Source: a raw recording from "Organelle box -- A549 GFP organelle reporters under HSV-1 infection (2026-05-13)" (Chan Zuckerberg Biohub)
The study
Live A549 human lung adenocarcinoma cells, each well carrying one GFP-tagged organelle marker, are left uninfected or infected with mCherry-tagged herpes simplex virus 1 (HSV-1) at MOI 3 and imaged on a spinning-disk confocal. The collection pairs organelle reporters with label-free, nuclear and virus channels.

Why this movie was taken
It is one field of the uninfected control, well D4 (9 fields; the matching infected well, C4, has 16). Top left: GFP-tagged EEA1, an early endosome marker, as a maximum projection that may not span the cells' whole depth. Top right: label-free phase reconstructed from brightfield, one plane. Bottom left: the virus's mCherry channel, one plane. Bottom right: Hoechst (DNA), one plane. There are 8 frames, every 3 h from 0 to 21 h after virus was added to the infected wells; 0.352 µm per pixel. Cells can move, divide or detach unseen between frames. Contrast is fixed, with gamma 0.7 for fluorescence; the brightest parts can saturate. Bleaching, drift and focus were not corrected. Fields of one well may overlap and are not independent replicates. The field was not chosen for any event.

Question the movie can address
Without virus, what do the EEA1 signal, the cells and their nuclei look like over 21 h, as a baseline for the infected well?

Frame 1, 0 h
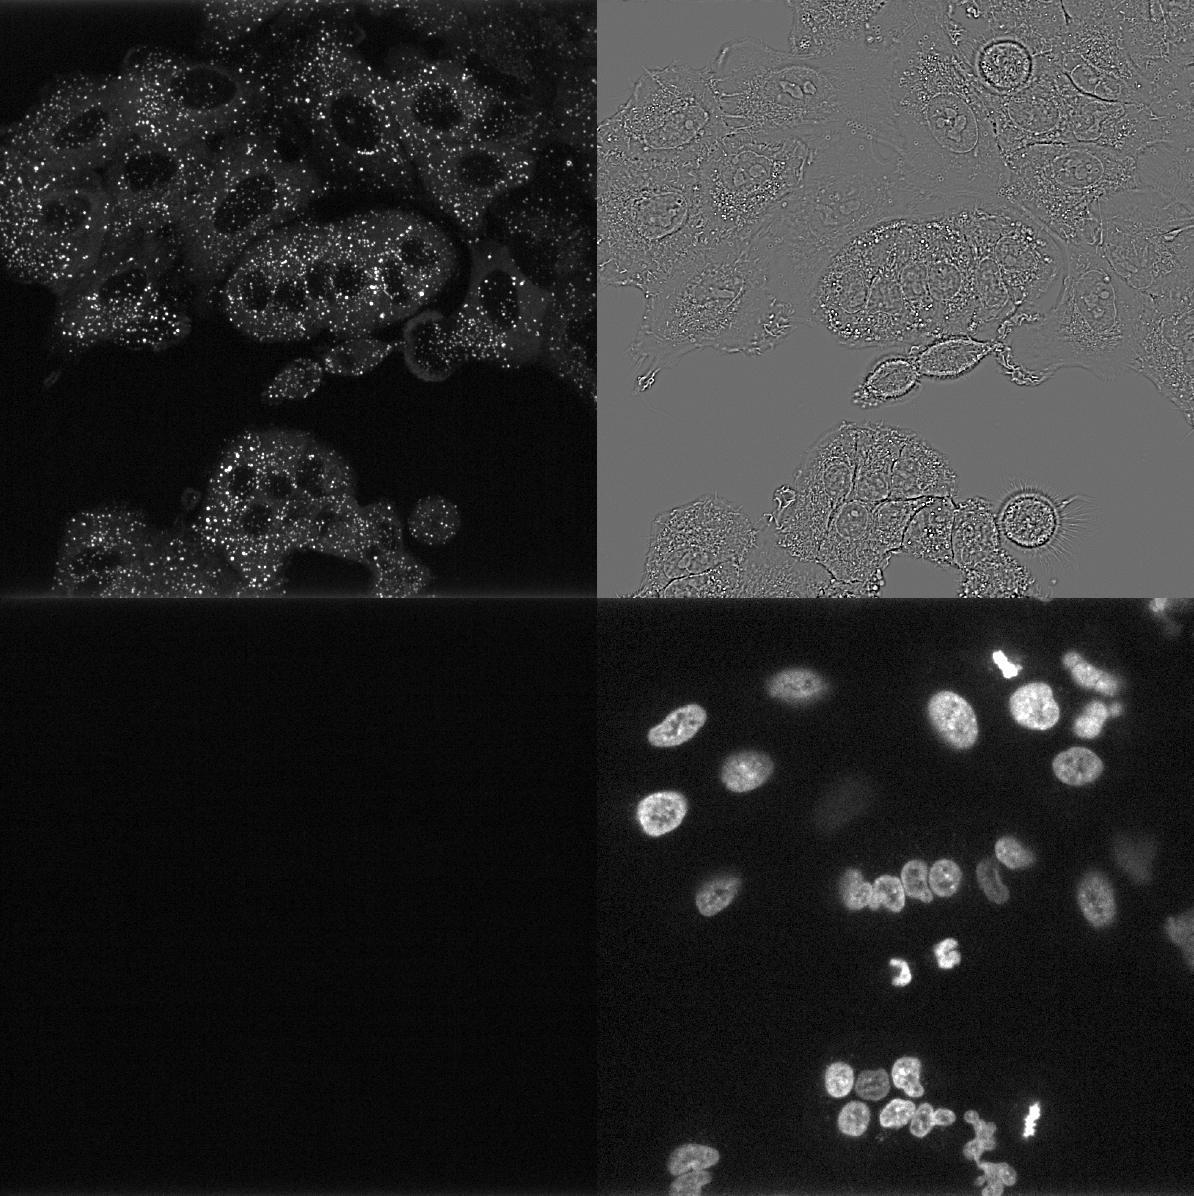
These A549 cells are an adherent, dividing lung epithelial line, and GFP-tagged EEA1 marks their early endosomes. From other work, EEA1 is recruited from the cytosol by Rab5-GTP and the lipid PI3P [PMC12162657], and tethers incoming endocytic vesicles so they fuse and their cargo can be sorted for recycling or degradation. This uninfected well shows how that system looks without HSV-1, so that changes in the infected well can be judged against ordinary growth and division.

At 0 h the early endosomes are abundant, discrete puncta through the cytoplasm of most cells, denser in crowded islands and beside some nuclei, over a fainter haze that is probably unbound EEA1. Nuclei stay as dark voids in that haze; the puncta projected over them probably lie above or below. Reporter level varies between cells. The virus channel is dark, as expected.

The cells form spread sheets and compact islands beside open substrate. In one oval island, nuclei sit so close together that cell borders are hard to resolve, so a multinucleated cell cannot be excluded. The population is cycling: two rounded cells carry dense, bar-like chromosome plates, consistent with metaphase, one still anchored by retraction fibres. Below the oval island, two joined small cells with compact, curved chromatin look like daughters finishing division. Several interphase nuclei are lobed, so irregular nuclear shape already exists without virus.

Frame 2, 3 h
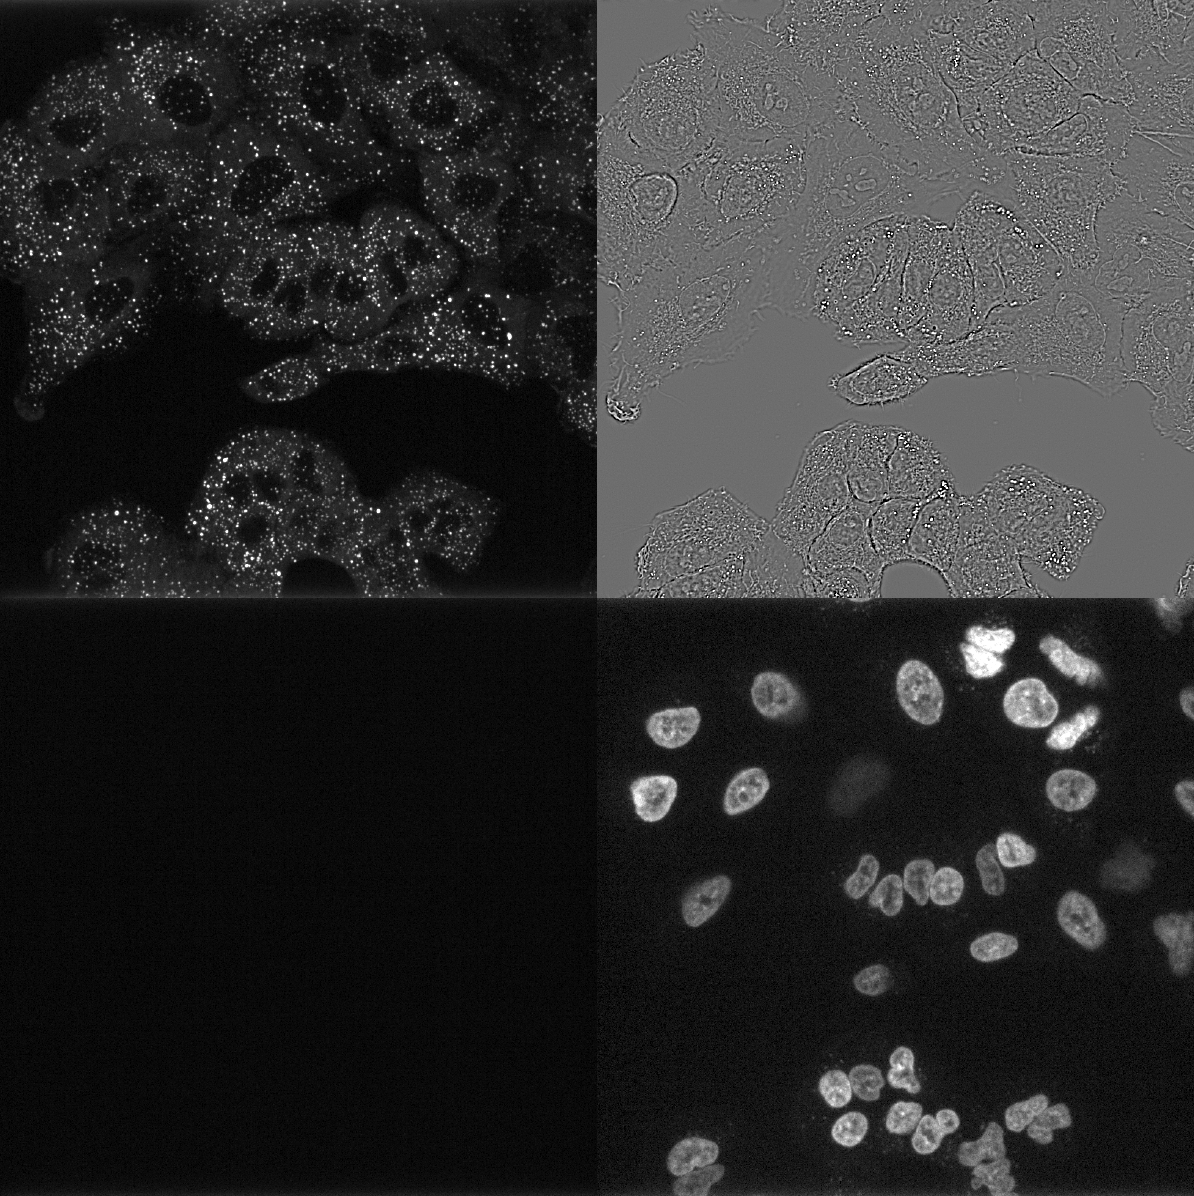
Three cells that were dividing at 0 h have left mitosis and are rebuilding interphase nuclei. Both metaphase plates have been replaced by pairs of adjacent nuclei in flattened cells. The upper pair is still bright, but its nuclei have already broadened, abut along one face and are indented, so their chromatin has largely opened. The lower pair is already lobed, so irregular nuclei can form at mitotic exit without virus. No border is clear between the lower two, so completed cytokinesis is not certain there.

The two small cells below the oval island are confirmed as daughters: their chromatin has opened into smooth oval nuclei. One has flattened against its neighbour, while the other remains compact and spindle-shaped, probably still re-establishing adhesion.

The oval island now shows borders between several nuclei, which makes a single multinucleated cell less likely. Its cells have probably flattened and shifted.

Faint Hoechst-positive specks lie in the cytoplasm around the upper pair and two elongated nuclei nearby. They could be dye in lysosomes, mitochondrial DNA or debris; without virus, they caution against reading cytoplasmic DNA signal as infection.

Early endosomes remain discrete EEA1 puncta, including in the daughters, with no obvious loss; dense patches persist in some cells, as at 0 h. The virus channel stays dark.

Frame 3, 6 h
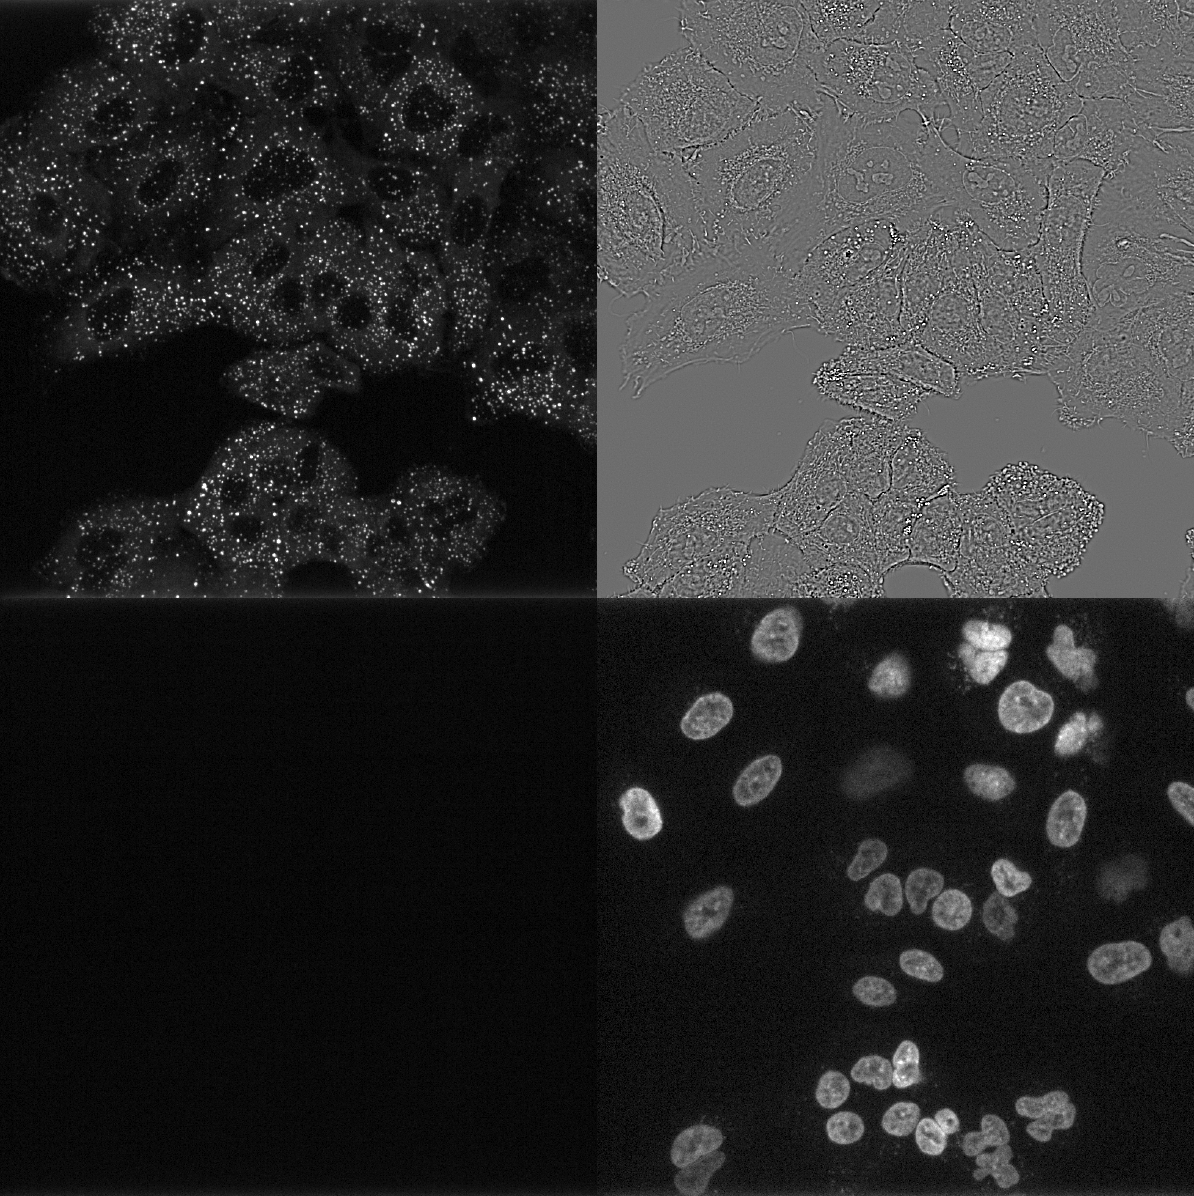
No mitotic figure is in view, but one cell has probably divided unseen. A large oval nucleus in the upper sheet has been replaced by two, each about half its area and together carrying about as much Hoechst signal. They lie about 50 µm apart, so the pairing is less certain than for close daughters.

Otherwise the cells spend this interval spreading, migrating and rearranging their contacts. The two daughters below the oval island are back side by side. The one that had flattened against a neighbour has moved about 26 µm toward its sister while that neighbour shifted away, and the spindle-shaped one has now spread. The earlier contact was therefore temporary. The oval island has flattened and joined the surrounding sheet, probably as its cells extended over substrate and formed junctions with neighbours.

Nuclear irregularity persists. The nuclei of the lower post-mitotic pair are still deeply lobed at least 3 h after division, so this is more than a brief stage of envelope rebuilding. Two bright, elongated nuclei in the upper sheet are lobed, as they were at 0 h; their dimming matches other nuclei, so it need not mean chromatin opening.

EEA1-positive endosomes remain dispersed puncta through these shape changes, and the virus channel is still dark.

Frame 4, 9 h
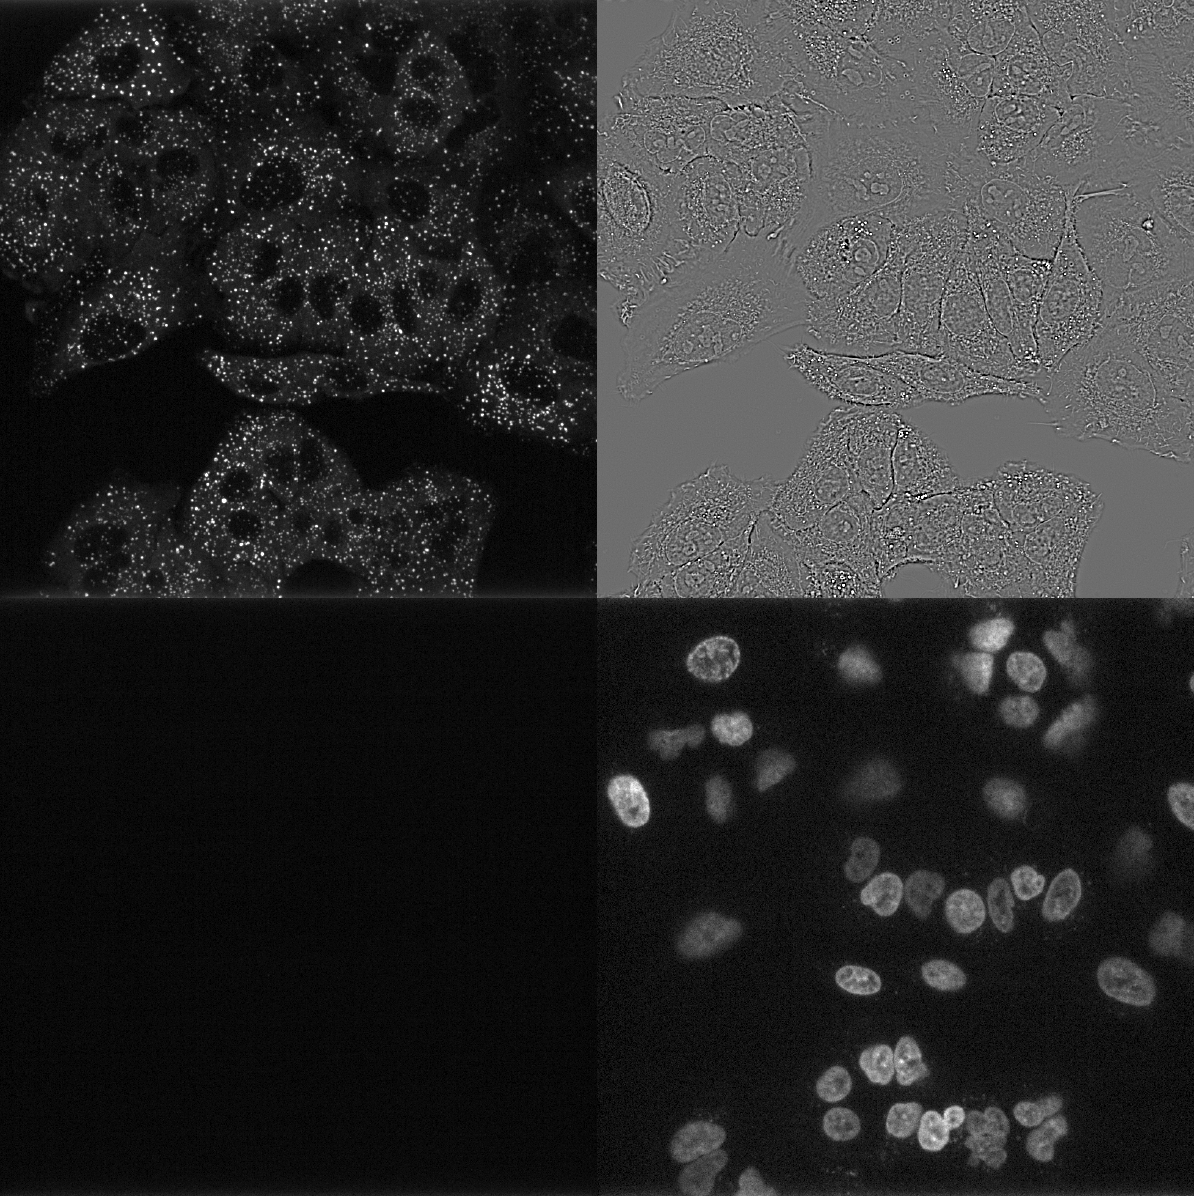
Three cells have probably passed through mitosis unseen within this 3 h gap, so the culture is still proliferating. In the left sheet, two large oval nuclei have been replaced by four smaller ones in a tight group of cells with new borders between them. In the upper right, one large round nucleus has given way to two adjacent smaller ones. One left-hand daughter nucleus is already lobed, again placing irregular shape close to mitotic exit. All three families contain dispersed EEA1 puncta, so daughters inherit early endosomes rather than losing them at division.

Above this left group, one nucleus shows coarser chromatin. This could be early condensation, but focus could also sharpen it.

Migration continues: the elongated cell beside the former oval island has moved about 27 µm along it, trailing a thin tail. The two sisters below have stretched apart, and one now reaches the right-hand sheet, narrowing the gap. The lower post-mitotic pair remains lobed, and the virus channel stays dark.

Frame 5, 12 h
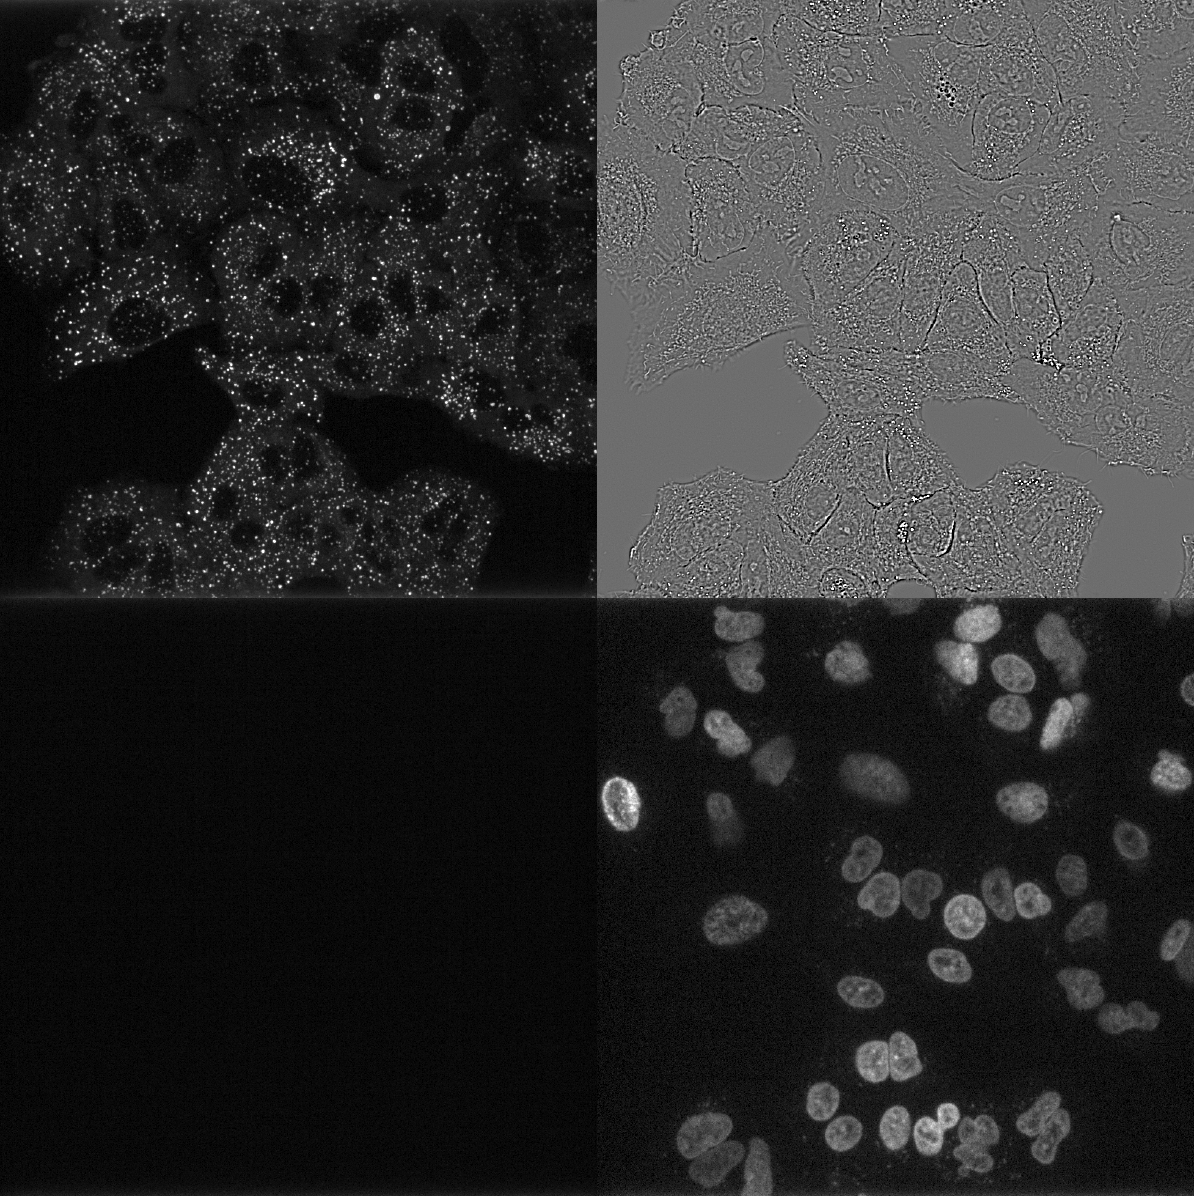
Three more cells have probably divided unseen, so proliferation continues without virus. The nucleus with coarse chromatin above the left-hand group has been replaced by two smaller, indented nuclei, which supports the earlier reading of chromosome condensation. Near the right edge of the open gap, one large oval nucleus has given way to two lobed ones. At the right end of the former oval island, one nucleus has given way to two dimmer ones. A large cell left of that island now has coarser chromatin, perhaps approaching mitosis, though focus could contribute.

The two sisters have now joined the sheets: one bridges to the lower sheet and the other has merged with the upper, splitting the open gap. Spreading and new contacts, along with division, are filling free substrate.

EEA1-positive endosomes persist in the daughters. In one large upper cell they have gathered beside the nucleus, perhaps through microtubule-based transport, so local clustering alone need not indicate infection. The virus channel stays dark.

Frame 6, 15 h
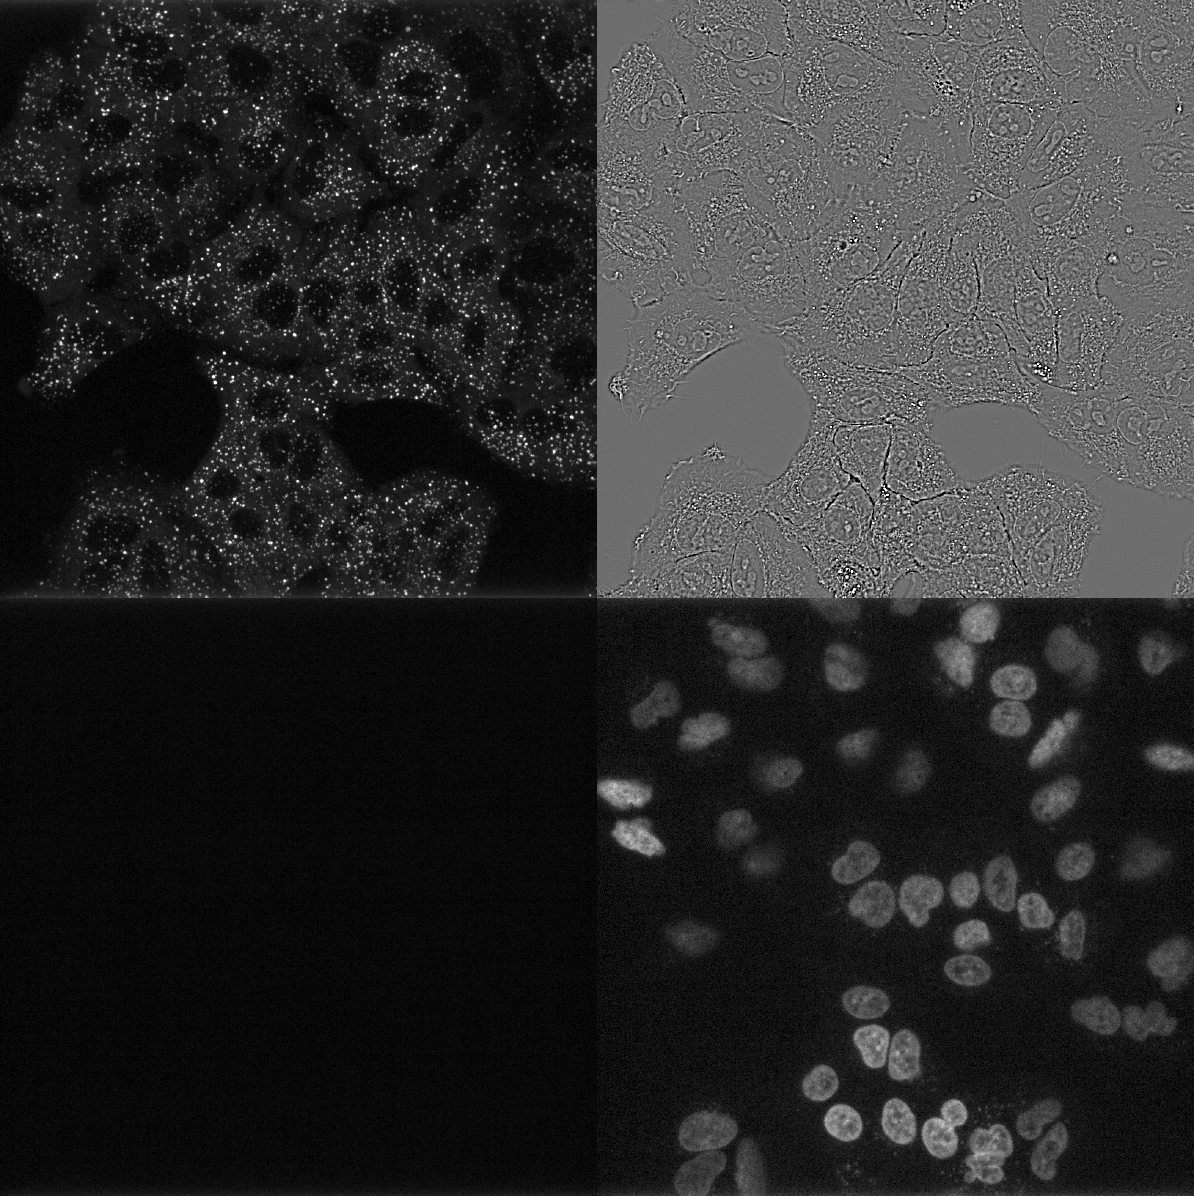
Four more cells have probably divided unseen, making this another proliferative interval. The bright round nucleus in the former oval island has given way to two smaller ones. At the left edge, a bright nucleus has been replaced by two bright, ragged-edged ones, consistent with chromatin still opening after mitosis. The large cell left of the island appears to have split too: its coarse nucleus is gone, and two dimmer nuclei lie about 36 µm apart, one in its old territory and one above it. This supports the earlier reading of condensation, though pairing these daughters is uncertain in the crowded sheet.

The large upper cell with EEA1 beside its nucleus has also been replaced by two cells. Both daughters still have endosomes gathered to one side of the nucleus, so the cluster was probably shared out at division rather than left in one cell. In human cells, Rab5 endosomes gather at the spindle poles in late G2 or prophase, before the nuclear envelope breaks down [PMC6163544], so the 12 h cluster may have marked a cell nearing mitosis.

The bridge between sheets holds, and the gaps on either side have each shrunk by about a tenth. Proliferation therefore both packs the existing sheet and accompanies its slow advance. Lobed nuclei persist lower down, and the virus channel remains dark.

